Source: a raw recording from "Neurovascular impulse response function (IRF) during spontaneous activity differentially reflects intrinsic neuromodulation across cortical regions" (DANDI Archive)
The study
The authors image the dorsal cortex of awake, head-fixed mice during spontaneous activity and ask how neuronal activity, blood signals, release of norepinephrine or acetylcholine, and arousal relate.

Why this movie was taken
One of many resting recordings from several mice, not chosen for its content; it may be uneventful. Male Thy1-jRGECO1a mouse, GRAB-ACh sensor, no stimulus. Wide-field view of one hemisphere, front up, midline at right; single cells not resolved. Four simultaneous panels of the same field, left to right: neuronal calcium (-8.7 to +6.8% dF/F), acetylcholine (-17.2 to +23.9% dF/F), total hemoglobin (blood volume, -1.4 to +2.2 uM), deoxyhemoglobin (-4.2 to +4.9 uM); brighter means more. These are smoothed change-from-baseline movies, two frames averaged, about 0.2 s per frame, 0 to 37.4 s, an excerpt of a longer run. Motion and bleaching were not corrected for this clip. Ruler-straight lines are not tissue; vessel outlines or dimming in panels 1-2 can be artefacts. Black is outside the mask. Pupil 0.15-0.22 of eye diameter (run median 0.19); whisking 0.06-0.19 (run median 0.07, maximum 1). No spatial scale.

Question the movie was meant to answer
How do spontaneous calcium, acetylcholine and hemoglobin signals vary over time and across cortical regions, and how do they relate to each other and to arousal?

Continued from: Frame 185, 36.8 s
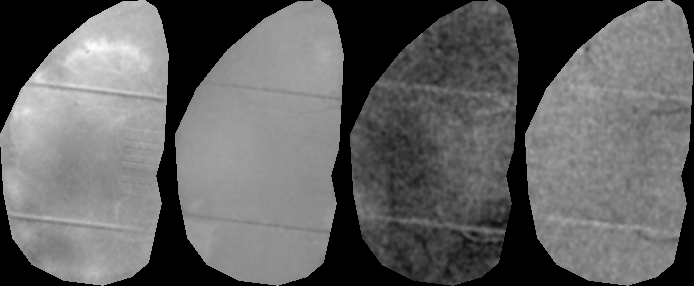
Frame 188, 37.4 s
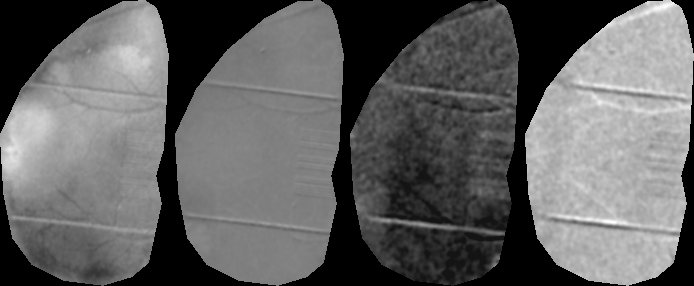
The cortex ends the clip in renewed oxygen drawdown, with excitatory neurons again firing in local bursts. Deoxyhemoglobin climbs across the hemisphere, mostly after 37.0 s, to well above baseline and brightens along vessels, probably veins. Total hemoglobin sinks further below baseline centrally and posteriorly. Slower inflow and greater extraction would explain this, as after the earlier hyperemias.

In frontal cortex, the arc of raised jRGECO1a fades and leaves a compact medial focus. Lateral cortex, perhaps somatosensory, dims slightly by 37.2 s, then bursts strongly by 37.4 s, while posterior cortex quietens to 3 to 4% below baseline. The lateral burst has no matching hemoglobin patch, so it is probably neuronal; its vascular response would fall after the clip. The darkened vessels in the calcium image probably reflect deoxyhemoglobin absorption.

GRAB-ACh keeps dimming everywhere but stays slightly above baseline, consistent with its being cleared. Local bursts thus continue without rising acetylcholine, unlike the three broad activations it accompanied. The pupil, at 0.22 in this last stretch, has not yet narrowed, so a fall in arousal is not confirmed here.

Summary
Excitatory neurons in awake mouse cortex fire spontaneously. Basal forebrain axons supply acetylcholine, and arterioles adjust inflow, so total hemoglobin rises as deoxyhemoglobin is washed out. The clip opened with excess blood (0.0 s), which ended within about a second. Acetylcholine peaked at 0.6 s, then waned to a central low at 9.6 s, while local calcium bursts moved among posterior, lateral and frontal areas.

Three widespread activations followed, at about 13.8 to 16, 24.6 to 28.2 and 34.6 to 36.2 s, each with rising acetylcholine. The first had two peaks (14.0 and 15.0 s), the second a medial peak (25.2 s) and a later posterior one (27.6 s), the third one (35.8 s). Blood volume began to rise within about 0.2 to 0.8 s of calcium onset, deoxyhemoglobin fell below baseline, and both reversed within a few seconds. A smaller cycle at 19.0 to 20.0 s had the blood response with only a small acetylcholine rise. Blood supply also swung after a quiet neuronal period (30.0 s). The clip ended with raised deoxyhemoglobin, low blood volume, fading acetylcholine and a strong lateral calcium burst (37.4 s). Arteriolar dilation is inferred.

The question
The movie answers much of this for one short stretch. Calcium varies fastest and most locally (21.0, 37.4 s). Acetylcholine varies over seconds, from frontally weighted (10.6, 22.4 s) to nearly even (29.2, 37.4 s). Deoxyhemoglobin is almost uniform; total hemoglobin has a broad part and a regional part.

Regional blood volume follows regional calcium. When the hemisphere average is removed, total hemoglobin trails calcium by about 0.8 to 1.2 s, with correlations of 0.4 to 0.75 by region, beyond what shifting the traces in time gives. Individual bursts differ: clear at 3.4, 19.0 and 21.0 to 21.6 s, weak or absent at 5.8, 27.4 and 30.8 s. Regional acetylcholine shows no such consistent relation to blood volume. The hemisphere averages of calcium and total hemoglobin are nearly unrelated (0.06), so a shared drive adds to the local one, as in mouse visual cortex, where hemodynamic activity splits into local and global components (PMC4922613). Deoxyhemoglobin instead mirrors average calcium almost without delay (-0.72), too fast to be washout alone, so residual optical mixing is possible; a similar imaging system describes hemoglobin correction for the green sensor (PMC11177117), and vessel-shaped dimming in the calcium image fits residual absorption.

Arousal: acetylcholine tracks the pupil (0.84 over 1.5 s means) and calcium does so less closely (0.74), while average blood volume does not rise with it (-0.33) and whisking relates little to acetylcholine (0.16). Cholinergic axons elsewhere also track pupil diameter (PMC10238096). With few independent swings in 37 s, this is suggestive, not proof of cause. Vessel-edge reversals are a steady rhythm of about 2 s, unrelated to whisking or to the four signals, so movement explains little of the slower changes.

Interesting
1. A bounded medial-frontal patch of GRAB-ACh stands out when acetylcholine is high (0.0, 14.4, 26.4 to 29.2, 35.2 to 36.4 s) and drops below its surroundings when it is low. It also appears in another recording of this mouse. It is thus probably a fixed property, such as denser input, sensor expression or a clearer window, not a separate release event; which one is uncertain. Histology of sensor and cholinergic axons, plus a non-binding GRAB mutant, would separate them.

2. Lateral-central cortex lags or falls low while medial and posterior-lateral neurons are active (14.2, 15.0, 25.0, 35.8 s). This could reflect lateral inhibition or withdrawn thalamic input. I am fairly sure of the pattern, not of its mechanism. Test it by averaging events over many runs, then imaging or silencing inhibitory neurons.

3. Broad activations with acetylcholine begin about 10 to 11 s apart (13.8, 24.6, 34.6 s), and the last follows a hemisphere-wide calcium trough (34.2 s). This could be slow arousal fluctuation, even drowsiness given the narrow pupil, but that is a guess. Three events cannot establish a rhythm, and the 19.0 s event breaks the pattern. Spectra and coherence with pupil and EEG over the full run would test it, with cholinergic silencing to test cause.

